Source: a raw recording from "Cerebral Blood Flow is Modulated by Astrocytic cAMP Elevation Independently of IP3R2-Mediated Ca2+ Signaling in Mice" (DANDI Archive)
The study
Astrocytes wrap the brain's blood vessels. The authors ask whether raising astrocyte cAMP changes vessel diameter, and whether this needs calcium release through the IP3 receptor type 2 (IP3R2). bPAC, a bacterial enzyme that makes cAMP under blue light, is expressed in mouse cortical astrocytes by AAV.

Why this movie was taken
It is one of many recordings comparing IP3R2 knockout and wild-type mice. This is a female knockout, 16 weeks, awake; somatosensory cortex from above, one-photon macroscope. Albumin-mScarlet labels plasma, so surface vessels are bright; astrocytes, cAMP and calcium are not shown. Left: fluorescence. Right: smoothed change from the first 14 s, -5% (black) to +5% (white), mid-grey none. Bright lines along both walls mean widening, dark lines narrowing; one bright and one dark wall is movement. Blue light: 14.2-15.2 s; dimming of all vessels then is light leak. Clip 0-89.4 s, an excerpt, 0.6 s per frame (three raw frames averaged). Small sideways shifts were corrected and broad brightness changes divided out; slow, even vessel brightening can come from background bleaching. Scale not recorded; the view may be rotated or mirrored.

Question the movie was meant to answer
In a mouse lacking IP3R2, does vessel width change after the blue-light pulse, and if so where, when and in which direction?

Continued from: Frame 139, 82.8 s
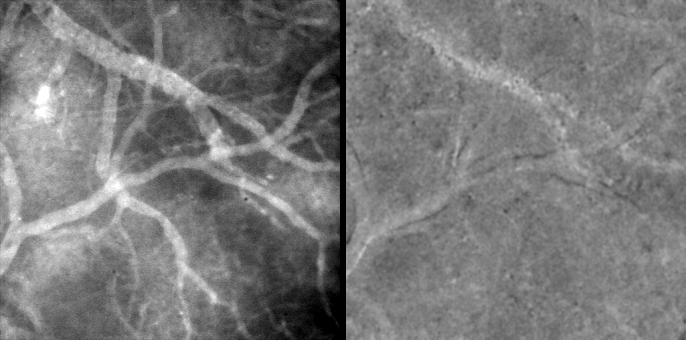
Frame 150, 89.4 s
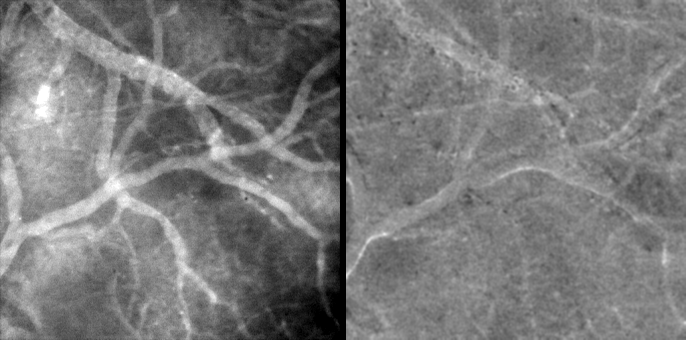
The arteries are flickering around resting calibre and do not hold the constriction I considered at 82.8 s. The dark upper wall of the arch fades at 84.0 s, returns at 85.2 s, is absent at 86.4 s and returns at 88.2 s, while the pale lower line varies inversely. The arch's two walls draw together and apart, and the other stretches of the tree follow in step, from about 3% below rest to nearly 3% above it. Such quick alternation, like that before the light, fits pulsation sampled slowly, or very brief vasomotion, better than repeated tissue shifts or lasting contraction.

At 89.4 s the lower line is strongest, along the arch and lower right branch, and the upper right branch also brightens, as the tree swings to about 3% wider. Both arch walls also lie slightly toward its lower side, so a small local shift explains why the line is one-sided. The pale lower wall kept at the trunk's left end faces a dimmed opposite wall, so it shows displacement there more than relaxation. Fine vessels brighten too, suggesting focus or plasma changes.

From 79.8 to 89.4 s the arteries average within 1% of their pre-light width. About 75 s after light, this knockout shows no sustained response. That is consistent with a lasting cAMP effect needing IP3R2, but cAMP is unseen and the wild-type comparison is needed.

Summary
Arterial smooth muscle sets the calibre of these pial vessels. bPAC in the astrocytes should make cAMP under blue light, but neither cAMP nor calcium is visible here. Before the pulse (14.2-15.2 s) the lower trunk and its branches, probably one arterial tree, held their calibre within about 1%, with one 3% flicker at 3.0 s. The cortex shifted at 14.4 s, and from 15.0 s the tree dilated: by 15.6-16.8 s it was about 7-8% wider, both walls of the trunk and arch moving outward. It was back at rest by 18.0 s. The upper trunk, probably a vein, did not take part. Similar dilations, each lasting about 1-3 s, came at 33.0-34.2 s (8%), 46.8-47.4 s (5%), 61.8-63.6 s (8%), 72.0 s (5%) and 75.6 s (4%), each with a cortical shift, probably as the mouse stirred. Widening often began after the shift and ended while the tissue was still displaced, so displacement does not explain it. Between episodes, and from 79.8 to 89.4 s, the arteries averaged within 1% of rest. Dark wall lines marked brief narrowings of up to about 3%, mostly like the flicker before light.

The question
Yes, briefly: the arterial tree widens by about 8% within 1-2 s of the pulse and recovers by 18.0 s. No sustained widening or narrowing follows up to about 75 s after light. A similar brief widening near 15-18 s appears in three other knockout recordings, one from this mouse, and in one of two wild-type recordings I compared, so it does not need IP3R2. Its cause is open: the same dilation recurs here without light, which points to startle, arousal or movement, although a direct light effect or fast cAMP action cannot be excluded. Other work finds that functional hyperemia is intact without IP3R2 (PMC9780254). The lack of a later response is consistent with a lasting cAMP effect needing IP3R2. It cannot prove that without confirmed bPAC activity, light-only controls, and more animals of both genotypes.

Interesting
1. The arteries dilate at almost every stir, without IP3R2 and while the large vein does not. Brief movements are known to drive arterial dilation through neuronal activity (PMC8802326). Confidence is good that calibre changes, low about relaxation versus pressure stretch. Recording pupil, movement and blood pressure with two-photon diameters, including trials without light, would test this.

2. Between dilations, stretches along the arterial tree widen and narrow together by 1-3% from one frame to the next. This may be the heartbeat or breathing sampled too slowly, or very fast vasomotion. Confidence is moderate that it is vascular, low about the cause. Imaging above twice the heart rate would separate these.

3. Fine vessels brighten at different times: thin loops near the lower branches at 20.4 s, and a thin vessel crossing the upper field at 89.4 s. Plasma and red-cell content may vary in small vessels, but focus could contribute. Confidence is moderate that brightness changed, low about the cause. Line scans with labelled red cells and focus monitoring would test it.

